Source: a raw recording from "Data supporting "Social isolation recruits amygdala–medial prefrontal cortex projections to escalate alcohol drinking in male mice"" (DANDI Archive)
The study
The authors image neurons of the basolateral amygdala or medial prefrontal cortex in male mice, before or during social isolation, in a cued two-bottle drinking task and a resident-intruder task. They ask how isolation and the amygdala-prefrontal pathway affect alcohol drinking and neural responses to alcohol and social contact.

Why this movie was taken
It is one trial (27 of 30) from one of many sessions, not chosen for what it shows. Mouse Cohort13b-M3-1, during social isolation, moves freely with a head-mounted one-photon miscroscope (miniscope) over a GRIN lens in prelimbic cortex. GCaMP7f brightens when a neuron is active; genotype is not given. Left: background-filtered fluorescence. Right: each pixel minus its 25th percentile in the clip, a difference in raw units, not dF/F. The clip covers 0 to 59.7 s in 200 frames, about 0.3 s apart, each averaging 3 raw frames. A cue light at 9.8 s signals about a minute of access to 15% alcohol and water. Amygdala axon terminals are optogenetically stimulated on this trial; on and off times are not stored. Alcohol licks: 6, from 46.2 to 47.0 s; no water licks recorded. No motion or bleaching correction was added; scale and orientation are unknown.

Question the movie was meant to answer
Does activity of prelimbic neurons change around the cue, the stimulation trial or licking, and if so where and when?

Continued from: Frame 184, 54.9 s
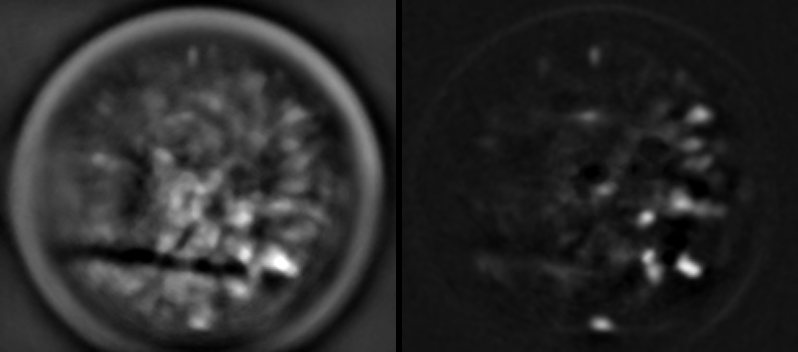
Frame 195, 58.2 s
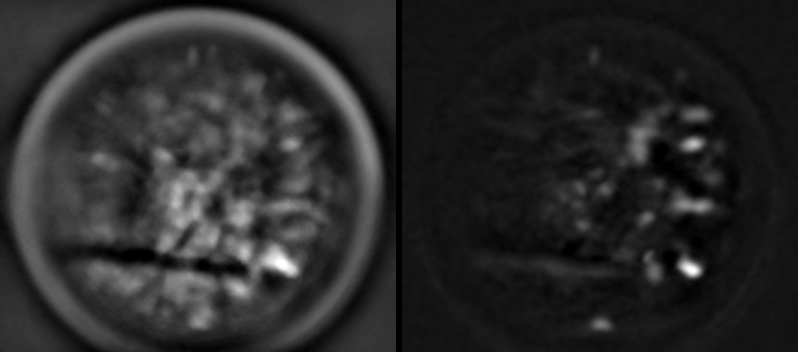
Prelimbic activity shifts toward the field edge and a diffuse central region 8 to 11 s after the last alcohol lick, while several earlier neurons decline. The compact neuron beside the field-edge group, the source overlapping the vessel's end with its small lobe, and the rim neuron across the vessel fade over several seconds, which suggests tapering firing as well as calcium clearance.

A field-edge cell climbs from 54.9 to about 57.0 s, clearly in the filtered view too, then eases slightly as its outer neighbour dims. In the nearer group, the tail brightens to about 57.3 s while the original soma weakens, so it is probably a separate cell rather than that soma's process.

A faint oblique band appears by 55.5 s; its outer end then grows into a broad patch by 57.6 s. The patch overlaps the elongated source active before licking, so some of the same cells have probably resumed firing, perhaps with out-of-focus neighbours. Several weak central sources emerge around then, two of them at the sites of the old central pair. The cell beyond the vessel's end fades until about 57 s and then rebrightens from 57.6 s. A vessel streak at 58.2 s shows slight movement, but the gain starts earlier and is far too large for it, so renewed spiking is more likely.

This late, staggered turnover again shows no clear shared lick or stimulation response.

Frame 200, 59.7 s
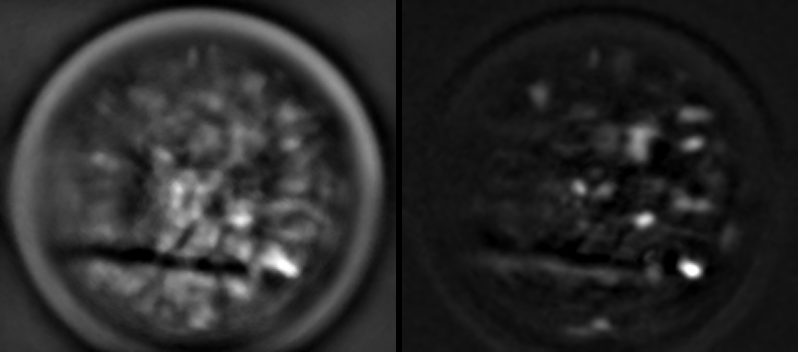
Prelimbic neurons are still changing partners when the clip ends, 11 to 13 s after the last alcohol lick. The compact neuron beside the field-edge group, or a cell overlapping it, brightens again from 58.2 to about 59.4 s and then levels off, clearly in the filtered view too, fitting a new burst whose calcium entry is coming into balance with clearance. An isolated source far from the vessel appears by 58.5 s and holds after 59.1 s. Among the weak central sources, one strengthens at the end as several neighbours fade; it lies where the second member of the central pair was active earlier, so that cell is probably firing once more.

The cell beyond the vessel's end stays bright, at the display's ceiling, even when the vessel streak vanishes at 58.5 s, as expected for continued spiking rather than movement. The broad patch persists, while the field-edge cells and the rim neuron across the vessel decline.

Across this trial, staggered turnover dominates before and after the cue, much of it by the same cells firing again. The rise around licking is a candidate for a shared response, but comparable rises occurred without licking, and one trial without stimulation times cannot assign its cause.

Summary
Prelimbic neurons brighten when spikes let in calcium that binds GCaMP7f, and they fade more slowly as firing slackens and calcium is cleared. Here most cells took about 2 to 7 s to lose half their signal, much longer than the well-under-a-second decay seen in other preparations (PMC10060165, PMC12045362), so firing probably tapers, or calcium clears unusually slowly. Throughout this trial a sparse active set kept changing, often through the same cells firing again.

Activity surged at 3 to 4 s among vessel-side and central cells, then fell to a low at the 9.8 s cue. From 10.2 to 14.4 s it strengthened in a row of cells, an irregular patch and a vessel-side neuron, and the raised area nearly tripled by about 15.5 s as a central group took over. A tight cluster of probably overlapping neurons dominated from about 28 to 33 s, and several neighbours joined at 33 to 34.5 s. A far-rim cell surged near 41 s, and signal halved between 44 s and the first alcohol lick at 46.2 s.

Several groups then rose together until about 48 s. Compact neurons took over by 51.3 s, and turnover continued to the end. Local excitation and inhibition could produce such handoffs, but neither was measured.

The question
The movie answers this only partly. Activity clearly changes around the cue, from a low at the cue to a peak about 5.5 s later. However, an equally large rise came before 4 s with no recorded event, and the isolated neuron bright after the cue began rising by 9.0 s. The row and vessel-side cells that strengthen from 10.2 to 14.4 s are candidate cue responses. Five other trials of this dataset, with and without stimulation, show swings of similar kind but no consistent change after the cue.

Around licking, the central patch, field-edge group and a cell at the vessel's end rise together (45.6 to 48.0 s). Tissue movement is too small to explain these gains. Yet the vessel-end cell began about 0.6 s before the first lick, part of the patch and a field-edge cell had risen together at 33 s without licking, and about as many cells joined in other bouts. A lick response is possible but not shown.

Stimulation effects cannot be identified without its timing. In other work, driving amygdala input activates some prelimbic neurons and suppresses others (PMC9803354). One trial cannot separate these causes, and the percentile subtraction hides steady activity and makes suppression hard to judge.

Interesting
1. The cluster's neighbouring cells brighten in turn (28.2 to 36.6 s). They could share input or excite one another locally. I am fairly confident of the sequence but unsure of its cause. Motion-corrected source extraction across all 30 trials, compared with time-shuffled data, would test whether the order recurs; two-photon imaging would separate overlapping cells.

2. The far-rim cell appears by 37.2 s, surges at 41.4 s and is still bright at the first lick, but is near its low level in the final frame. It could track approach or anticipation. The activity is convincing, but its meaning is a guess. Aligning it to tracked position on approaches with and without drinking would test this.

3. Neighbours come back together. Two touching central cells fire at about 5 to 7 s and again at 14 to 25 s, with the same one leading, and the row's two outer members return at 35 to 37 s. Such partners could belong to recurring ensembles. I am confident that the same sites return, but overlapping light inflates how alike neighbours look, and two episodes are few. Testing whether the pairs recur across the 30 trials, more often than after shuffling each cell's timing, would decide.

